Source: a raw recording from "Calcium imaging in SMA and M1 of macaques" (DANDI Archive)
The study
The authors image projection neurons in deep layers of the supplementary motor area (SMA) or primary motor cortex (M1) of four awake rhesus macaques, at rest or reaching to touchscreen targets for reward. They ask how activity differs between these conditions, and whether neurons are active in synchrony or in repeating sequences.

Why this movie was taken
It is one of many recordings, here the SMA of male macaque U, 4 years old, at rest with no task or stimulus. An AAV expresses GCaMP6f mainly in projection neurons; it brightens as calcium rises with firing. A head-mounted one-photon miniscope views the tissue through an implanted gradient-index lens. Left: raw fluorescence, mostly out-of-focus glow. Right: the same field as local dF/F above each pixel's 25th percentile, glow removed, from 0 (black) to +1.8% (white); active neurons appear as bright spots, fine speckle is noise, and tissue movement can outline vessels or steady spots. 150 frames, 0 to 29.8 s, 0.2 s apart, each averaging two raw frames (10 Hz), pixels binned 4x4. Scale not recorded. The excerpt was placed around one randomly chosen event from the authors' event table; it may be uneventful. Motion and bleaching are uncorrected; the picture may be rotated or mirrored.

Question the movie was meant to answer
Does local fluorescence change in SMA while the animal rests and, if so, where, when and for how long?

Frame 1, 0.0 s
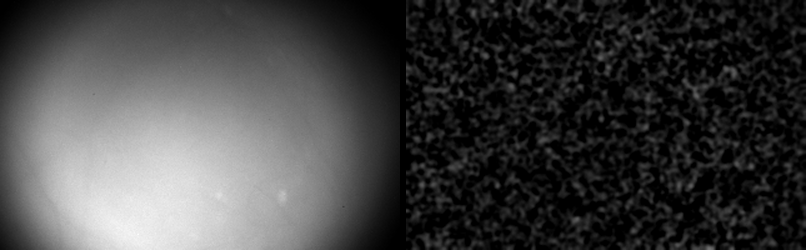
Projection neurons in the deep layers of the supplementary motor area carry its output toward other motor areas, the striatum, brainstem and spinal cord, and in other work SMA is tied to preparing and sequencing movement. Here many of them should express GCaMP6f. When such a neuron fires, voltage-gated channels admit calcium, which binds the sensor's calmodulin domain and brightens it within a few hundred milliseconds at most; pumps and buffers then clear the calcium, so fluorescence outlasts a burst by around a second. Single spikes may well go undetected with one-photon imaging through a lens. With the monkey at rest and no cue, the recording probes whether these cells fire spontaneously, alone or together.

At this moment no neuron shows a convincing calcium rise: dF/F holds only dim, fine speckle, with no cell-sized spot standing clear of it. The raw view shows two compact bright bodies above the diffuse glow from labelled tissue outside the focal plane. Neither has a matching dF/F signal, so their fluorescence is near its own baseline. They are probably cell bodies with abundant sensor or raised resting calcium, though autofluorescent material could look the same. The quiet does not mean silence, since sparse firing could sit below this noise.

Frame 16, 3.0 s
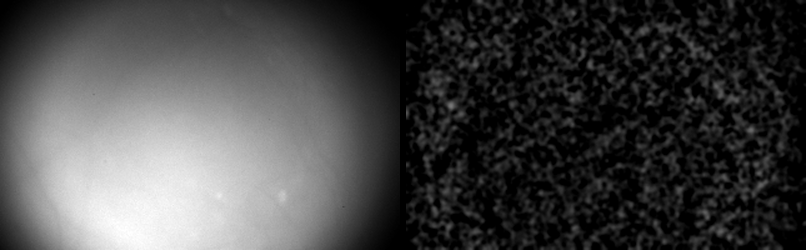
No individual projection neuron shows a clear calcium transient over these three seconds. The dim dF/F specks change place from sample to sample, and none persists for the second or so expected of a GCaMP6f response to a burst. The two bright bodies keep their place and still have no dF/F counterpart, so any firing in them is too sparse to detect here.

The tissue as a whole does change, between 2.4 and 3.0 s. The diffuse glow brightens modestly and by nearly the same proportion in strongly and weakly labelled tissue, while dF/F gains faint patches and oblique streaks, with darker zones near the side margins. A shared calcium rise in out-of-focus cell bodies, dendrites and axons could do this, since their signals blur together. So evenly proportioned a change also suits a drop in blood absorption, which alters the light reaching and leaving all labelled cells in one-photon imaging (in mouse cortex, PMC12119086), or axial movement. Vessels and bodies show almost no sideways shift. Whether the glow falls back over about a second will help separate these.

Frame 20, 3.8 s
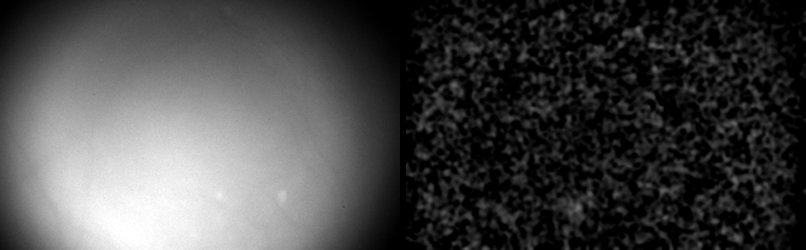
One projection neuron, or a small group just out of focus, may be starting a calcium rise. A soft dF/F patch, somewhat broader than the speckle, appears at 3.6 s in brightly labelled tissue and is stronger at 3.8 s. Noise rarely holds its place for two samples, and a fast onset that persists is what GCaMP6f would do after a short burst. The patch is faint and not sharply bounded, so I hold this as a candidate. It lies well away from both bright bodies, nearly as far from the nearer one as the two are from each other, so the source would be a cell with no conspicuous resting fluorescence. Those bodies still show no clear rise. Brief brighter specks elsewhere, such as those at 3.2 s, do not persist.

The oblique streaks have faded, but the diffuse glow has not fallen back; it has levelled off since about 3.4 s. That weakens the idea of one brief shared calcium burst, and leaves slower haemodynamic change, axial tissue movement or sustained background activity.

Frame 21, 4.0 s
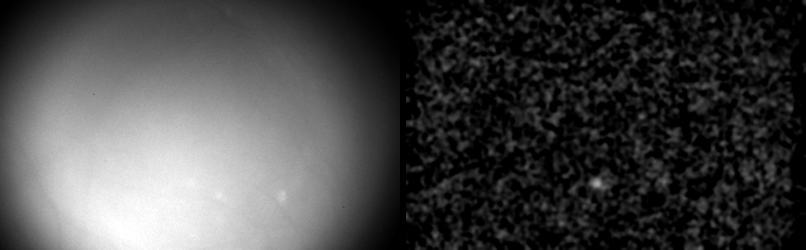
A projection neuron probably begins a calcium transient here, the first convincing single-cell candidate in this recording. A compact, cell-sized dF/F spot with a soft halo appears within one 0.2 s step, clearly brighter than any speckle, where only background was present at 3.8 s. That abruptness fits a short burst of spikes opening calcium channels and GCaMP6f binding the calcium. The halo is probably light scattered from a soma slightly out of focus. The cell lies near the closer bright body but not on it, so it is inconspicuous at rest, and neither bright body rises with it.

The broader patch I proposed at 3.6–3.8 s was a separate source a short way off and has now faded into speckle. Two samples are few for a transient, but a weak, out-of-focus response could be that short, so it stays an unconfirmed candidate.

Faint oblique streaks return, hinting at slight tissue movement. The bright bodies shift by no more than a few percent of their width, which argues against a large sideways shift, but a decay over about a second is still needed to confirm firing.

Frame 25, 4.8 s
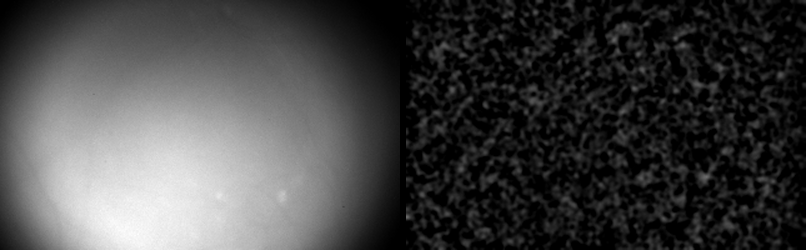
The neuron completes a short calcium transient and returns to baseline, which supports a brief burst of firing. Its dF/F spot stays strong and compact at 4.2 s, is only a dim remnant in about the same place at 4.4 s, and can hardly be told from speckle by 4.6 s. Calcium entry has probably stopped by then, with buffers, pumps and Na⁺/Ca²⁺ exchange lowering free calcium as GCaMP6f releases it.

The visible event lasts roughly 0.4–0.6 s, so my earlier requirement of a decay over about a second was too strict: a small GCaMP6f response can sink below this noise sooner. A momentary focus shift is less likely, since the two bright bodies show no matching change.

The diffuse glow also falls most of the way back between about 4.2 and 4.8 s, ending a rise of roughly two seconds. It is evenly proportioned across the field and slower than this cell's response, which suits a haemodynamic or axial-movement cause, though pooled background activity is not excluded.

No other cell shows a comparable rise, so this firing looks isolated. The faint patch near the farther bright body at 4.8 s is too weak to call.

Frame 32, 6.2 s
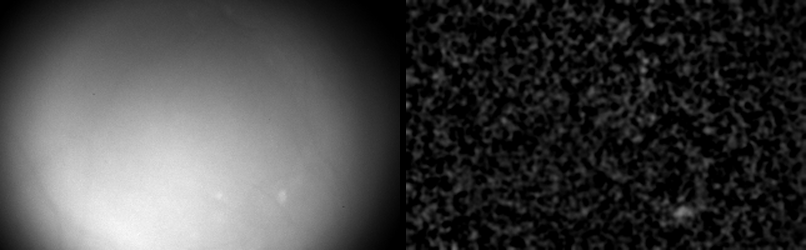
A projection neuron probably starts firing near the end of this interval. Its cell-sized dF/F spot may begin as a faint, broad patch at 5.8 s, stands clear of the speckle at 6.0 s, and persists, smaller and dimmer, at 6.2 s. That fits rapid calcium entry after a short burst, with light scatter softening the soma's outline. The cell lies beside the larger bright body, which shows no matching rise. It is not the 4.0 s neuron, which sits much nearer the smaller body. The roughly two-second gap gives no sign of synchrony.

A second cell beside the same body is probably weakly active first. The faint patch I set aside at 4.8 s stays in one place, over a dim spot, through about 5.8 s. Curved edges nearby at 5.0–5.2 s show slight sideways movement, which does leave paired light and dark edges on the bright body itself. The patch has no such dark partner, so about a second of low-rate firing explains it better than movement.

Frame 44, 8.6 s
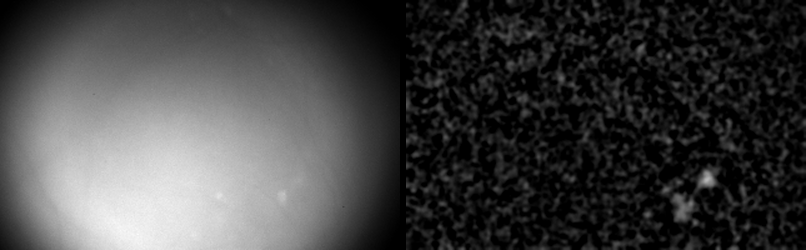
A projection neuron beside the larger bright body probably keeps firing in repeated short bursts, and a second starts near it at the end. The first cell's dF/F signal brightens again at 6.6 s, weakens through 7.0–7.4 s, peaks near 7.8 s, dips at 8.0 s and peaks again at 8.4 s, then is broader and dimmer at 8.6 s. It never clearly reaches baseline, so each new calcium influx probably arrives before GCaMP6f has recovered.

By 8.6 s a separate compact spot appears on another side of that body, where the weak patch sat at 4.8–5.8 s. It is probably that same dim source, now more active; its persistence is still untested. The cells overlap in time, but the second rises well after the first, so this is not evidence of synchrony.

Small movements of the bright body are a poor explanation. It moves by at most a few percent of its width, and each flanking signal is a rise without the matching fall that a shifting edge would leave. A broad, faint patch at 8.6 s far across the field, in dim tissue, is one sample old.

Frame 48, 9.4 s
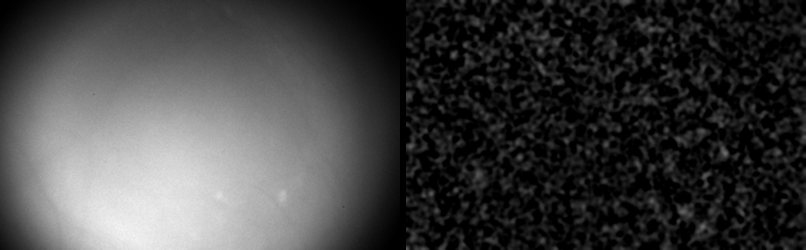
Both neurons beside the larger bright body now fall toward baseline, probably because their firing has stopped or become too sparse to detect. The second cell is strongest at 8.6 s, then dims in place and is nearly lost in the speckle by 9.4 s. Holding its position for about 0.6 s answers my doubt about its persistence and supports a calcium transient: a short burst, then clearance by pumps and exchangers while GCaMP6f releases its calcium.

The first cell becomes compact and somewhat brighter at 8.8 s, perhaps from a few more spikes. It then weakens, leaving a faint trace at 9.4 s after roughly three seconds of fluctuating activity.

A third source, far across the field in dim tissue, is probably weakly active too. Its broad, faint patch holds one place from 8.6 to 9.2 s and fades by 9.6 s, beginning close to the second cell's onset. Shared input could link them, but one overlap may be chance, and the first cell had been firing for over two seconds. The similar decays need not mean coordination, since the sensor imposes its own decay.

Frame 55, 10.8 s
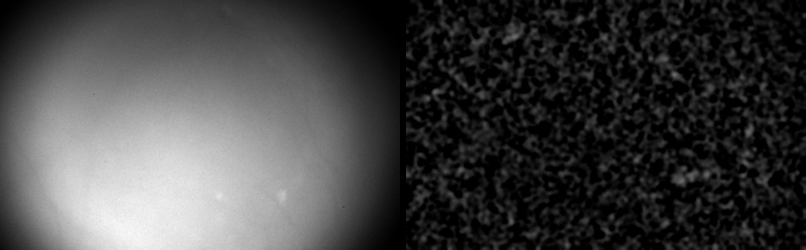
A projection neuron beside the larger bright body probably fires another short burst just after 9.4 s, after only a brief pause. A cell-sized dF/F spot rises within one 0.2 s step at 9.6 s from a faint trace in the same place. It holds position at 9.8 s, dims slowly from 10.0 s, and by 10.6 s is only a weak remnant. The fast rise and slower fade fit calcium entry during a few spikes, then clearance as GCaMP6f releases calcium. The source overlies the dim spot beside that body, so it is the second cell firing again.

The first cell, on the body's other flank, probably keeps firing weakly, since a dim signal stays at its place from 9.8 to 10.4 s. A new patch at 10.8 s, near the second cell but not on it, is one sample old.

Far across the field, in dimmer tissue, the distant source active at 8.6–9.2 s returns. Its patch is faint but keeps one place through 10.4–10.8 s, which makes weak firing more likely than noise. It gains as the second cell fades, so the two are not locked together.

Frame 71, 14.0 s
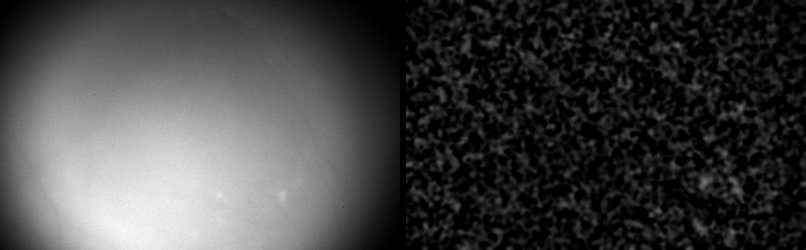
The second cell, the dim source beside the larger bright body, probably fires another brief burst after a short quiet spell. Its position is indistinguishable from speckle at 11.2–11.8 s. A faint, unsteady dF/F patch appears there from 12.0 s, peaks as a compact, cell-sized spot at 13.0 s and is much dimmer by 13.2–13.4 s, as expected when calcium entry stops and pumps and exchangers clear it. Neither bright body shows a matching rise. The return to one place suggests a cell that fires intermittently at rest, with no cue.

By 14.0 s the patch is broader and brighter again, probably from a few more spikes, since vessels and bright bodies neither shift nor sharpen measurably. A second, elongated patch just beyond it is one sample old.

The flank patch from 10.8 s is gone by 11.4 s, which gives firing there no support. The distant source stays faintly visible to 11.0 s, is doubtful at 11.4 s and is absent by 11.8 s, so its weak activity lasts about a second. No other cell joins the 13.0 s event, so there is still no sign of synchrony.

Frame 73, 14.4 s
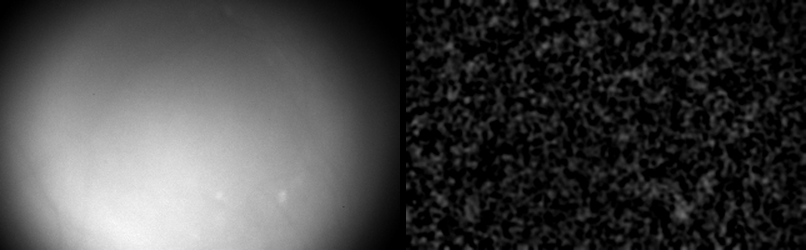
The second cell, the dim source beside the larger bright body, probably did fire a few more spikes, as I suspected at 14.0 s. Its dF/F patch tightens into a brighter, cell-sized spot in the same place at 14.2 s, then drops to a weak, diffuse remnant by 14.4 s. A small added calcium entry followed by clearance would do this. The vessels keep their contrast and position, so a large focus shift is unlikely to explain the fade.

The elongated patch beyond this cell is lost in speckle by 14.2 s, too brief to support firing there.

At 14.4 s a new soft patch appears on the opposite flank of the bright body, at the place of the first cell. It may be that cell resuming, but it is only one sample old, so I leave it open. It rises as the second cell fades, which gives no sign of synchrony.

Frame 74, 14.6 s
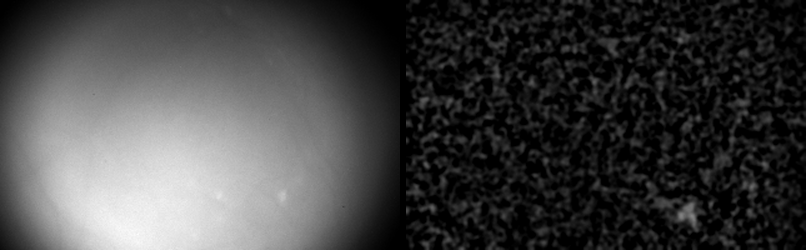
A projection neuron on the flank of the larger bright body opposite the second cell is probably firing, so the soft patch I left open at 14.4 s gains support. Its dF/F signal has now lasted two samples and grown brighter and larger. This fits further calcium entry from a short run of spikes, with GCaMP6f still binding calcium rather than releasing it. It is probably the first cell resuming, since it sits in the place active from 6 to 9 s.

The signal also spreads toward the bright body and becomes lobed. Two neighbouring cells, or a soma and its dendrite, may overlap there. Vessels show no measurable shift or refocusing, so movement is a weak explanation; a smooth decay in place would favour firing further.

The second cell's remnant keeps fading. A broad, faint patch beyond it is only one sample old. No distant cell joins in, so synchrony still has no support.

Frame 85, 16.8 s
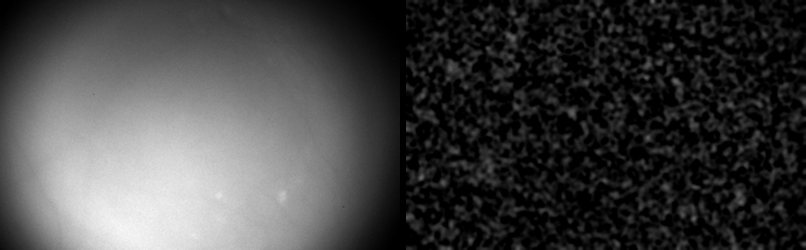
Two neurons flanking the larger bright body are probably active together for about a second, the closest pairing so far. The first cell's dF/F signal stays high from 14.6 through 15.8 s, which fits repeated spikes refilling calcium as fast as pumps and exchangers remove it. On the opposite side the second cell jumps to a compact, bright spot at 14.8 s, weakens at 15.0–15.2 s and brightens again at 15.6 s, probably two small bursts.

By 16.0 s both are much dimmer. The first cell brightens once more at 16.2 s, perhaps from a few late spikes, then sinks slowly toward speckle by 16.8 s. That fade in place meets my test for firing.

A shift of the bright body is a poor explanation, because it moves by only a few percent of its width and the flanks brighten without the darkened edge a shift would leave. At 16.2–16.8 s the distant source seen near 9 and 11 s is again faintly present, while the flanking pair wanes. Two neighbours overlapping, with staggered onsets, do not establish synchrony.

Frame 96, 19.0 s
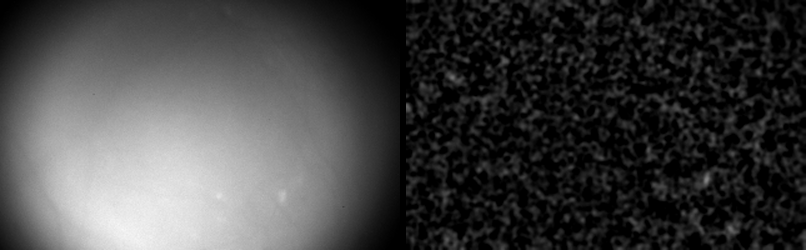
The second cell, the dim source beside the larger bright body, probably fires another burst after a quiet spell. Its place is near speckle at 17.6–18.0 s. A small, elongated dF/F patch appears there at 18.2 s, becomes a bright, rounded, cell-sized spot by 18.6 s, and is a narrow remnant at 19.0 s. That growth fits calcium still entering or GCaMP6f still binding it, followed by clearance. This repeated return to one place favours an intermittently active neuron at rest. Neither bright body rises with it, which makes movement a weaker explanation.

Far across the field, in the glowing tissue and away from the distant source seen earlier, another patch holds its place from 16.8 to 17.8 s and is lost by 18.0 s. It is probably a weakly active or out-of-focus neuron, but it fades before the second cell rises, so the two do not fire together. On the bright body's opposite flank, a dim signal recurs between 17.4 and 18.4 s at the first cell's place, so that cell is probably still firing a few spikes.

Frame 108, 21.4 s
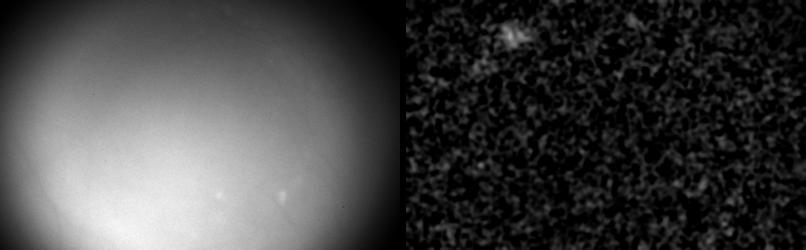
A projection neuron far from the bright bodies, in the dim part of the field, probably begins a sustained run of firing, the clearest activity outside the usual pair of flanking cells since the 4.0 s event. Its place is only speckle through 20.6 s; a broad, mottled dF/F patch is present at 21.0 s, then is brighter and more compact in the same place at 21.4 s. That growth suggests spikes are still admitting calcium faster than pumps and exchangers remove it. It is the distant source that was faintly active near 9, 11 and 16.5 s. The breadth probably reflects a soma above or below focus, or a few neighbours firing together. Both bright bodies hold their place without responding, which makes tissue movement less likely. A slow decay in place would strengthen the case for firing.

A weaker patch beside it at 21.4 s is too new to call a second cell.

Beforehand, the second cell near the larger bright body reaches baseline at 19.4 s but fires again at 19.6 s, a compact spot that weakens over the next few tenths of a second. Faint flickers recur there at 20.6 and 21.2 s, without following the distant cell's growing signal.

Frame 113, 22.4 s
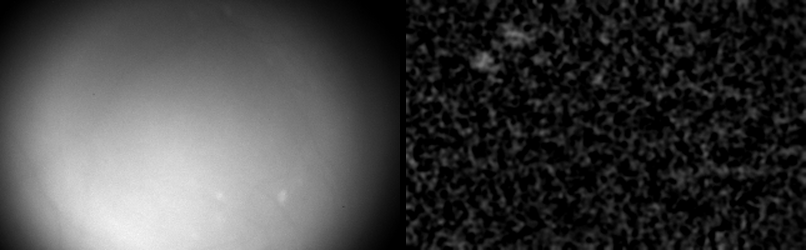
Two neighbouring projection neurons in the dimly glowing tissue are probably active together, the best-supported pairing so far. The weak patch I held back at 21.4 s now counts as a likely second source: it stands clear of the speckle at 21.6 s, strengthens by 21.8 s, and stays in place beside the first through 22.2 s. The first holds near its peak from 21.4 to 22.0 s, which suggests continued spiking, and then starts to fall. By 22.4 s both are dimmer but still well above the noise, as expected when GCaMP6f releases calcium while pumps and exchangers clear it, perhaps with a few spikes still arriving.

The second rises about 0.4 s after the first, so they overlap without starting together. Shared input could recruit both in turn, but chance overlap would look similar; the staggered rise makes two parts of one cell less likely, without excluding it. The bright bodies stay put and show no rise, which argues against whole-field movement, and no other cell joins, so this is at most local co-activity.

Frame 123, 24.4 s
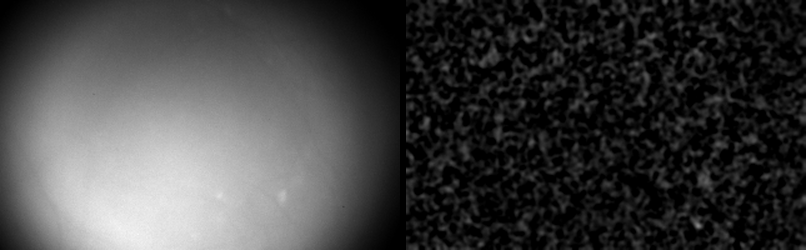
The two neighbouring projection neurons in the dimly glowing tissue fade toward baseline, probably as their firing thins out, but neither quite reaches it. Both still show clear dF/F signal at 22.8 s. By 23.4 s they are faint, and a low signal remains at both places through 24.4 s, weaker than their peaks yet steadier than speckle. Their clear overlap therefore lasts nearly two seconds from 21.6 s, with a longer weak tail. This fade outlasts the earlier brief bursts, so occasional spikes probably keep admitting calcium while pumps and exchangers clear it. At 23.0 s one cell stands out while its neighbour is weak, which hints at two separate sources, though the difference is near the noise. The bright bodies stay put, so a slow decay in place favours firing over movement.

At 24.4 s, weak patches appear on two sides of the larger bright body. One is at the second cell's place; the other lies beyond the first cell's. They are one sample old and only modestly above noise, so renewed firing is untested.

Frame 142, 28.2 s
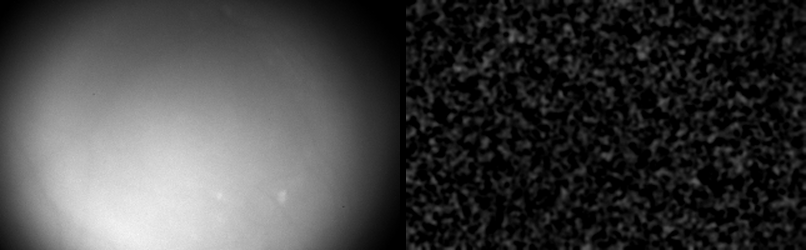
The two neighbouring projection neurons in the dim, distant tissue probably fire again, weakly, while the cells beside the larger bright body stay quiet. The first distant source brightens at 25.0–25.2 s, its neighbour joins at 25.2 s, and both dim by about 25.6 s. They then remain slightly above their early baseline, with small flickers of the first at 27.4 and 28.2 s. That fits a few scattered spikes keeping calcium a little raised, although slow drift in resting fluorescence could add to it. The pair again overlaps, but the signals are too small to time their onsets.

Of the two flank patches I left untested at 24.4 s, the second cell's is still faintly there at 24.6 s and then fades, so a few spikes are possible. The outer one leaves a weaker trace near 25.0 s. Faint patches near that flank at 26.4 and 27.0 s do not share one position, so they give little support for firing. Both bright bodies keep their place and brightness, so the view has not been lost.

The flanking cells have therefore probably fallen silent or fire too sparsely to detect, which fits intermittent spontaneous activity rather than a regular rhythm.

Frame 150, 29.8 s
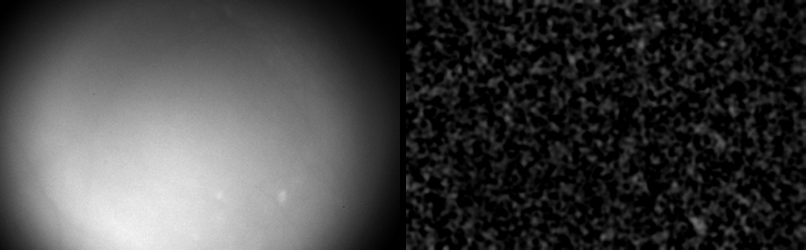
A projection neuron beside the larger bright body probably fires, ending the quiet stretch near that body just before the recording stops. Its place is near speckle through 28.8 s. A compact, cell-sized dF/F spot then appears within one 0.2 s step at 29.0 s, is broader and dimmer at 29.2 s, still present at 29.4 s, fainter at 29.6 s, and brighter again at 29.8 s. Fast calcium entry, partial clearance and a few later spikes would produce this. It is probably a third cell, because it lies just beyond the first cell's place and far from the second's, and both of those stay at background throughout.

Oblique streaks in dF/F accompany the onset at 29.0 s, and a vessel runs close by, so slight movement may contribute. The field shows almost no measurable shift, and the spot persists as a rise with no darkened partner, which favours firing. The recording ends before its decay can be followed.

The weak activity in the dim distant tissue at 28.2–28.4 s sinks lower, and an elongated patch elsewhere at 29.8 s is only one sample old. No second cell convincingly joins, so this firing looks local and gives no evidence of synchrony.

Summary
Deep-layer SMA projection neurons carry motor output. When they fire, calcium enters and GCaMP6f brightens, then dims as pumps and exchangers clear it. In this resting monkey most of the labelled tissue stayed near baseline, while a few cells probably fired intermittently. One cell gave an isolated transient of about half a second from 4.0 s. Beside the larger bright body, one flanking cell fluctuated from about 6 to 9 s and resumed at 14.4–16.4 s. A second, over a dim source, was weakly active at 4.8–5.8 s and rose near 8.6, 9.6, 13.0, 14.2, 14.8, 15.6, 18.6 and 19.6 s. Far away, one source was faintly active near 9, 11 and 16.5 s, then strongly from 21.0 s with a neighbour, overlapping for nearly two seconds; both flickered again near 25.2 s. Another weak source in glowing tissue was active at 16.8–17.8 s. The cells near the larger bright body were then mostly quiet until a third one rose at 29.0 s. Neither bright body showed a convincing rise, so strong resting fluorescence did not mark the active cells. The early rise in diffuse glow lasted about two seconds and was evenly proportioned across the field, which suits haemodynamic change or axial movement, but its cause is unproven.

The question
Partly answered. Local fluorescence does change at rest. It changes mainly beside the larger bright body (6.2 s, 8.6 s, 13.0 s, 14.6 s, 18.6 s, 29.0 s), near the other bright body (4.0–4.4 s), and in distant dim tissue (21.4–22.4 s). Most rises last about 0.4–1 s; the first flank's fluctuations last about three seconds and the distant activity over two, with a weak tail. The 0.0 s frame shows the speckle for comparison; patches as faint as that at 14.0 s are less certain. Sideways movement stays within a few percent of a bright body's width and the main signals lack the darkened edge a shift would leave, so movement is a poor explanation for them. Exact durations and cell identities are unsettled, because signals approach noise. Local overlaps occur, but synchrony and repeating sequences are not established.

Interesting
1. Activity recurs at two or three places around one bright body that does not itself rise. Active cells may cluster there, with the body a poorly responsive, overfilled cell or autofluorescent material. Confidence in recurrence is moderate to high, in the explanation low. Test with source extraction, and two-photon imaging or histology.

2. The two distant neighbours rise about 0.4 s apart, fade together and flicker again. Shared input could recruit both, but one cell's soma and dendrite, or chance, would look similar. Confidence that activity occurred is high, that there are two cells moderate. Test by comparing unmixed traces across the full recording with time-shifted controls.

3. The second flanking cell returns at irregular intervals of roughly half a second to three and a half seconds without any cue, then is mostly quiet after about 21 s. This may reflect fluctuating network drive, or small unmonitored movements. Confidence is moderate. Test with longer recordings alongside video, muscle activity and arousal measures.

